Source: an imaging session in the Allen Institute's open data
# Parvalbumin cells that surge together across visual areas when the pupil narrows

Parvalbumin (PV) interneurons are usually described as local servants. Each collects excitation from the pyramidal cells around it and returns inhibition in proportion, so two PV cells side by side ought to behave much alike. In this mouse, some did not. While dots moved on a screen, one PV cell in the lateromedial visual area was uncorrelated with a PV cell 63 µm away, yet rose and fell almost in lockstep with cells in two other cortical areas. It belonged to a group of seven that responded little to the screen and doubled their fluorescence for a few seconds at a time, mostly when the mouse sat still with a small pupil.

The remaining cells followed the screen, and they held surprises too. Moving dots drove them strongly, large gratings barely did and even quietened a few, and some cells preferred orderly motion while others preferred noise.

## The cells and the experiment

PV cells are mostly fast-spiking basket cells, which inhibit the cell bodies of pyramidal neurons and help set the gain and timing of cortical output. Their inputs are dense but not uniform: each is most strongly connected with pyramidal cells that share its visual preferences (Znamenskiy et al., 2024, Neuron).

A five-month-old female mouse, with the calcium indicator GCaMP6s in her PV cells, was imaged for 69 minutes in the Allen Institute's OpenScope programme. Four areas were recorded together, each at two depths between 127 and 269 µm, roughly layer 2/3. Labelling was sparse, and bright cells often appeared in both planes of an area. Counting each once leaves 35 cells: 4 in primary visual cortex (V1), 13 in the lateromedial area (LM), 9 in the posteromedial area (PM) and 9 in the rostrolateral area (RL).

The mouse had no task. She was head-fixed on a wheel and ran 15% of the time. She saw twelve minutes of small grating patches, then two minutes each of large gratings, grey screen and black screen. Then came 2,024 one-second presentations of moving dots on black, half a second apart, over 51 minutes. The dots filled a small central disc, a large field, or both, moving in different directions. Their coherence, the share of dots travelling the same way, was 100%, 60% or occasionally 0%.

Activity is given as a percentage of each cell's usual fluorescence, with the surrounding tissue's glow subtracted. A cell's "dot response" is its extra activity when the large field appeared, compared with the disc alone.

## An ensemble that crosses area borders

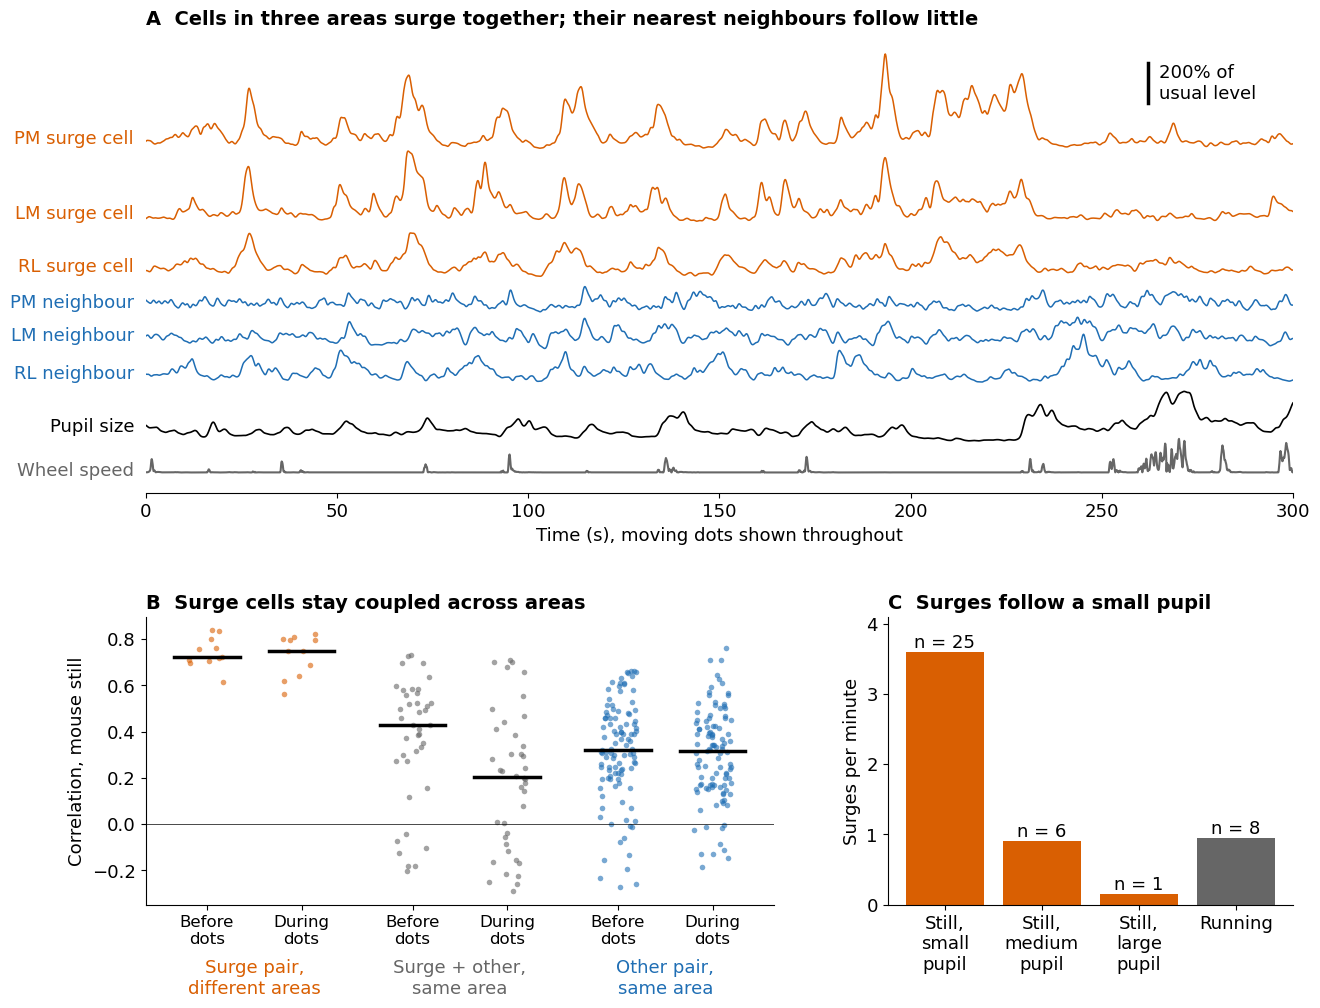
**1. Seven cells in three areas act as one.** Five cells in PM, one in LM and one in RL formed a tightly correlated group before any dots were shown, and they stayed together through the dot period. With the mouse still, members in different areas had a median correlation of 0.75, as high as members in the same area (0.77). Their correlation with other PV cells in their own area was 0.43 before the dots and only 0.20 during them (panel B). The three surge cells in panel A each had a neighbour 55 to 65 µm away, with which they correlated at −0.26, 0.00 and 0.19 during the dots. The LM and RL pairs had correlated at about 0.5 beforehand, so much of their independence probably comes from the dots.

The group produced 81 surges. A typical one reached 99% above the usual level and lasted 5 seconds at half height. Surges occurred during patches, gratings, grey screen, black screen and dots, so they need no particular stimulus. No area clearly led: fast fluctuations in PM, LM and RL lined up to within 60 ms, less than one imaging frame.

Movement of the brain is an unlikely cause. Surge cells rose by 59 to 182% at the peak of these events, while small bright specks in the tissue, which should be sensitive to focus, typically changed by 3%. The group's correlations were the same with or without subtracting the surrounding glow.

The group's border is soft, however. The other 28 cells rose by a median of 20% in a surge, and a few followed it closely. The seven are best seen as one end of a continuum. Such close timing across areas suggests a common input, perhaps from higher-order thalamus or from cortical feedback, that reaches some PV cells much more strongly than others. The source is a guess.

**2. The surges mostly belong to low arousal.** While the mouse sat still in front of the dots, surges came 3.6 times a minute in the third of the time when her pupil was smallest. They came 0.9 times a minute in the middle third and 0.15 times a minute in the widest third (panel C). The group's activity was best predicted by pupil size 2.4 seconds earlier, with a correlation of −0.63. The pupil's light reflex does not explain this, because the relation also held earlier under steady average brightness (−0.52).

A small pupil seems to permit surges without dictating them. With pupil size accounted for, surge cells in different areas still correlated at 0.66. Eight of the 46 surges in the dot period came during running, but these may be a different kind of event. They were smaller, about 70% against 120% in stillness, and during running the group's correlation across areas fell to 0.4, like that of ordinary cells within an area.

Other work offers a mechanism. In V1, the basket-type Pvalb-Tac1 cells are suppressed in alert and running states relative to quiet, synchronised ones. Across interneuron types, that pattern goes with the expression of inhibitory receptors for acetylcholine (Bugeon et al., 2022, Nature). Falling acetylcholine could release such cells just as the cortex slips into synchronised activity. Neither acetylcholine nor cell subtype was measured here. What this session adds is that state-bound PV cells in different areas share the same individual events.

## What the surges mean for vision

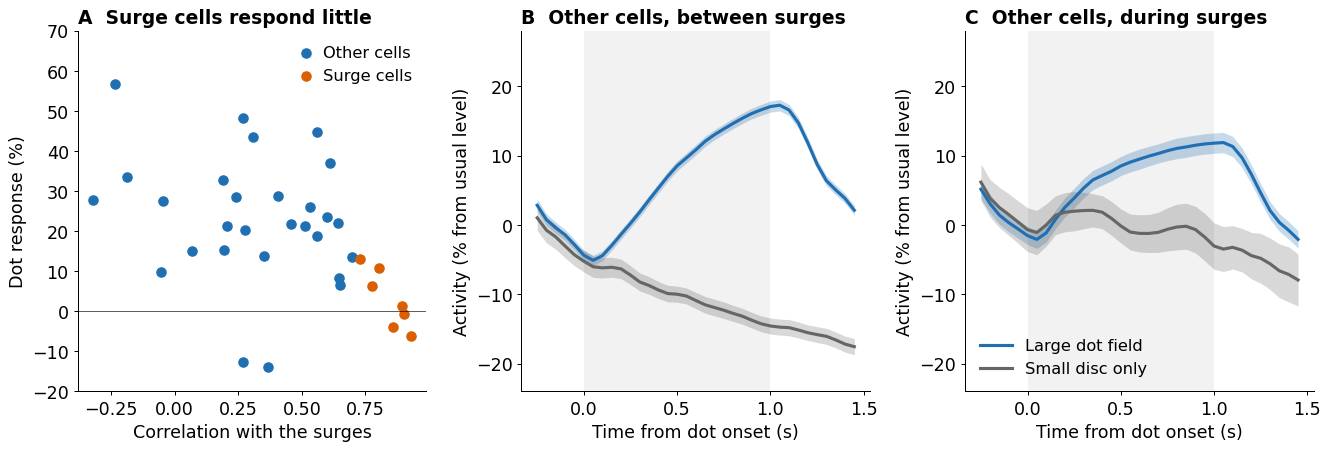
**3. Surge cells respond little, and during surges the other cells follow the screen half as well.** The large dot field drove 29 of the 35 cells. The median response was 22% outside the group and 1% inside it, although three members reached 6 to 13%. Cells that followed the surges more closely before the dots began had weaker dot responses later (rank correlation −0.52; panel A), a trend owed mostly to the seven themselves (−0.21 without them). Small patches revealed a preferred region of the screen in 27 of the 28 other cells, but in only two of the seven.

Surge cells are not blind, though. All seven were slightly modulated by the direction of the dots, and together they identified it about as well as seven other cells (41% against 43% correct, with chance at 25%). They lack the large net excitation that the others receive. Some may also look at parts of the visual field that the screen covered poorly.

When a surge was under way, the dot response of the 26 driven cells outside the group fell from 26% to 13%, and it fell in 25 of them. The remaining fraction was 0.49 (95% interval 0.38 to 0.64). A smaller pupil admits less light, but among trials with similarly small pupils the fraction was still 0.54.

It is tempting to conclude that surge cells inhibit their neighbours, but panels B and C show little net suppression. Activity with the large field hardly changed, from 14% to 11% above the usual level. The main change came when the large field was absent. Between surges the cells then sank to 13% below their usual level; during surges they stayed at 1% below. Internally generated activity apparently fills the gaps between stimuli, though it could also mask a weakened visual input. The local pyramidal cells would then receive inhibition that is steadier and says less about the screen.

## Dots excite where gratings do little

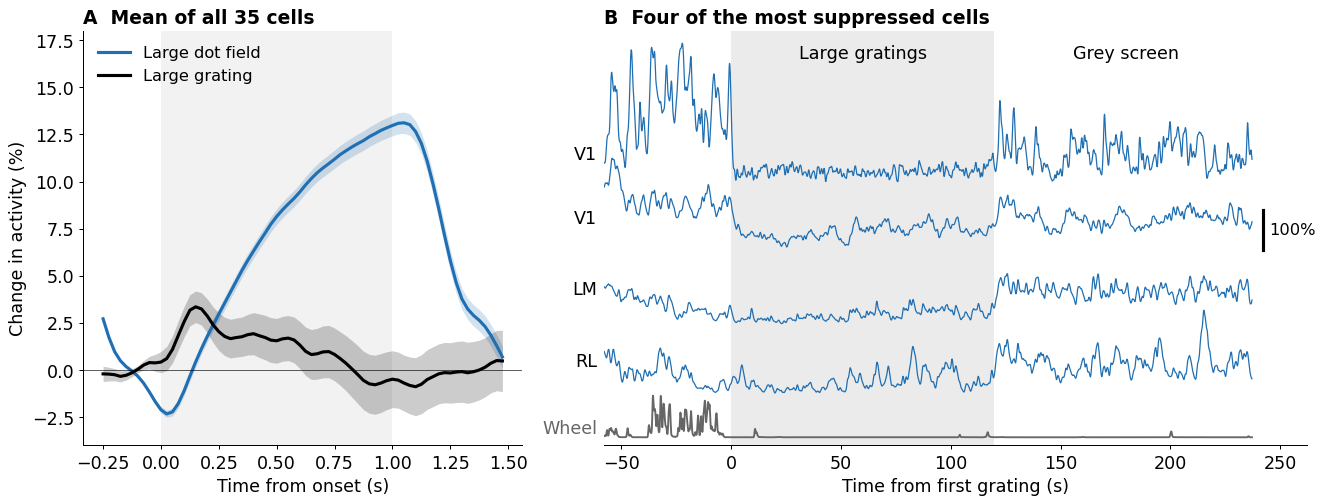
**4. Large gratings gave little sustained drive and suppressed a few cells.** Gratings of 80% contrast, drifting at 4 Hz, gave ten cells a brief rise within the first quarter second. By the second half of the presentation, at most two cells were reliably above their starting level. This is not for want of trials: sets of 80 dot presentations in the still mouse, matching the 80 gratings, revealed sustained rises in 25 to 30 cells. Nor were the cells indifferent to gratings as such, since small patches with the same stripe width, drift rate and contrast drove most of them.

Over the whole grating period, 24 cells were less active than on the grey screen that followed, twelve by more than a quarter. Much of this is probably the aftermath of running, which ended just before the gratings began. The median deficit shrank from 28% in their first minute to 1% in their second, and an earlier bout, with only patches on the screen, was followed by a shallower dip in as many cells.

A minority do seem to have been suppressed by the gratings themselves. Six cells were still more than a quarter lower in the second minute, one LM cell by 54%. One V1 cell went flat at the first grating and resumed only after the last (panel B, top). When the gratings ended, with the mouse not running, seven cells jumped by more than they had at any comparable still moment during the patches.

The probable mechanism is surround suppression. Large uniform gratings recruit somatostatin interneurons (Adesnik et al., 2012, Nature) and reduce pyramidal firing, although somatostatin cells alone do not account for the effect (Dipoppa et al., 2018, Neuron). PV cells would lose their main source of excitation. Patterns containing many orientations partly escape this suppression (Balla et al., 2025, Nature Communications), and dots are such a pattern. But the dots also brightened a black screen, whereas gratings replaced grey, so pattern and brightness cannot be separated here.

## A motion code hidden in the average

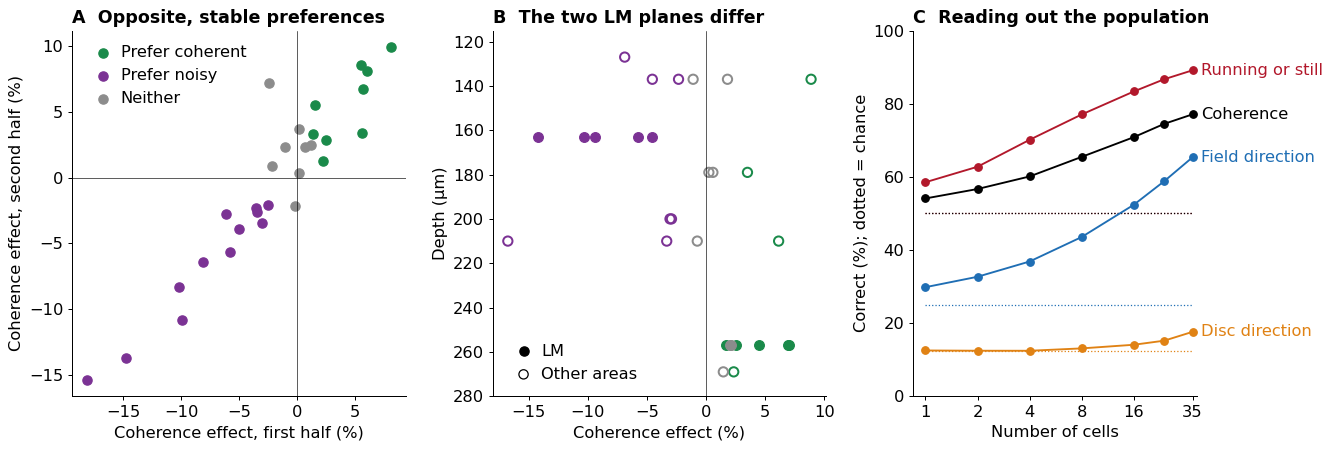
**5. Some cells prefer noise and others prefer order.** Averaged over the 29 driven cells, coherence hardly mattered: responses were 25%, 25% and 23% at zero, 60% and full coherence. That flat average conceals a continuous spread of opposed preferences. Twelve cells weakened as motion became orderly, from 34% to 31% to 24%. Nine strengthened, from 17% to 19% to 24%. Eight showed no reliable preference.

Each cell's coherence effect, its response at full coherence minus that at 60%, was very stable. It correlated at 0.94 between the two halves of the dot period (panel A), and at 0.87 between stillness and movement. All twelve noise-preferring cells kept their preference in each of the four main directions, so they were not merely shown the wrong direction. The surrounding glow, which may include a cell's own branches, leaned the same way (correlation 0.77) but only about a third as far.

In LM the preference changed with depth (panel B). All five driven cells at 163 µm preferred noise, while five of seven at 257 µm preferred coherence and none preferred noise. The other areas showed no clear depth trend (rank correlation 0.14), and RL had both kinds at both depths. Excitatory cells respond more to coherent motion in the lower visual field (Sit and Goard, 2020, Nature Communications), but these PV cells showed no such trend.

A cell that pools pyramidal inputs of every preferred direction could respond best to noise, which excites all of them a little and may evoke less surround suppression. Coherence-preferring cells may instead draw on inputs that already integrate motion over space. Both explanations are untested.

**6. Direction is weak in each cell but readable from a few dozen.** The direction of the large field modulated 32 of the 35 cells, and 16 of those favoured the same horizontal direction. Tuning was shallow. In a typical driven cell, the worst of four directions still gave 62% of the best response, and across cells direction explained a median of about 3% of trial-to-trial variation.

These small biases add up (panel C). On held-out, fully coherent trials, one cell identified which of four directions was shown 30% of the time. Eight cells reached 44%, sixteen reached 52% and all 35 reached 65%, with no plateau in sight. At 60% coherence the whole population managed 55%. It also told the two coherence levels apart on 77% of trials. This is the code expected if each PV cell sums many tuned inputs with slightly uneven weights.

The eye also drifted according to the dots' direction, probably through the optokinetic reflex, and its movement alone identified that direction on 48% of trials. The cells were not simply reporting this: with eye movement, pupil and running accounted for, they still reached 62%. These behaviours did not predict coherence (49%).

The central disc, the focus of the protocol, barely registered. Its direction was read out at only 18% when it appeared alone, against a chance level of 12.5%, and hardly above chance within a moving surround. Geometry is the likely reason. The 23 well-defined receptive fields were about 31° wide and centred a median of 32° from the middle of the screen, with only two within 15°. One of those two, a V1 cell, rose by 19% for the disc alone and by 3% when a differently moving surround was added. The session therefore says little about how PV cells separate figure from ground.

## Running and the passage of time

**7. Running raises some cells and lowers others.** During the dots, running raised activity in 18 cells and lowered it in 10, with changes from −32% to +44%. Cells of opposite sign shared the same planes, while the bright specks typically changed by 2%. Cells largely kept their ranking from the few running bouts on the grey background earlier (rank correlation 0.73). Eight cells distinguished running from stillness 77% of the time, and all 35 did so 89% of the time.

Running did not measurably amplify the average dot response, which was 1.09 times its size in quiet stillness (95% interval 0.94 to 1.23). Direction became harder to read: with both coherence levels pooled, accuracy was 55% during running against 70% in stillness between surges. Mixed effects of running on PV cells are known from V1 (Dipoppa et al., 2018). They probably reflect a balance, different in each cell, between added excitation and added inhibition from other interneurons.

**8. Responses have a stable timing and hardly tire.** The 25 most strongly driven cells reached half their peak between 0.26 and 0.61 seconds after dot onset, times that include the indicator's slow rise. Their order held between the two halves of the dot period (correlation 0.83), but did not follow the hierarchy of areas. Cells deeper than 250 µm were somewhat earlier, at 0.40 against 0.49 seconds. Both sets began to rise at about 0.17 seconds, so the deeper cells mainly levelled off sooner, with little sign of earlier input.

The very first dot presentation, which followed two minutes of black screen and found the mouse running, evoked the largest response of all 2,024, about four times the average. Beyond that opening there was no sign of fatigue. Responses in successive fifths of the dot period were 24%, 26%, 21%, 28% and 29%, and direction readout stayed between 59% and 64%. Repeating a direction did not weaken the next response, and a two-second rest from the large field did not strengthen it. Freshly moving dots may keep recruiting different inputs, so that none is used long enough to wear down. These figures are relative to each cell's current brightness, which typically halved over the session, probably through bleaching and drift of focus.

## What to take from one mouse

In this animal, PV inhibition in the upper layers was not a single signal. Most cells reported what was moving in their part of the visual field, each with stable preferences for coherence, direction and running. A minority mainly reported an internal event shared across areas, and during that event the rest followed the screen less closely.

The sample is small, and sparse labelling may favour unusual cells. Five of the seven surge cells lay in PM and none among the four cells in V1, which hints at a regional bias but cannot establish one. Whether surge cells are a distinct molecular type, or ordinary basket cells wired into a long-range network, is the main question this recording leaves open.

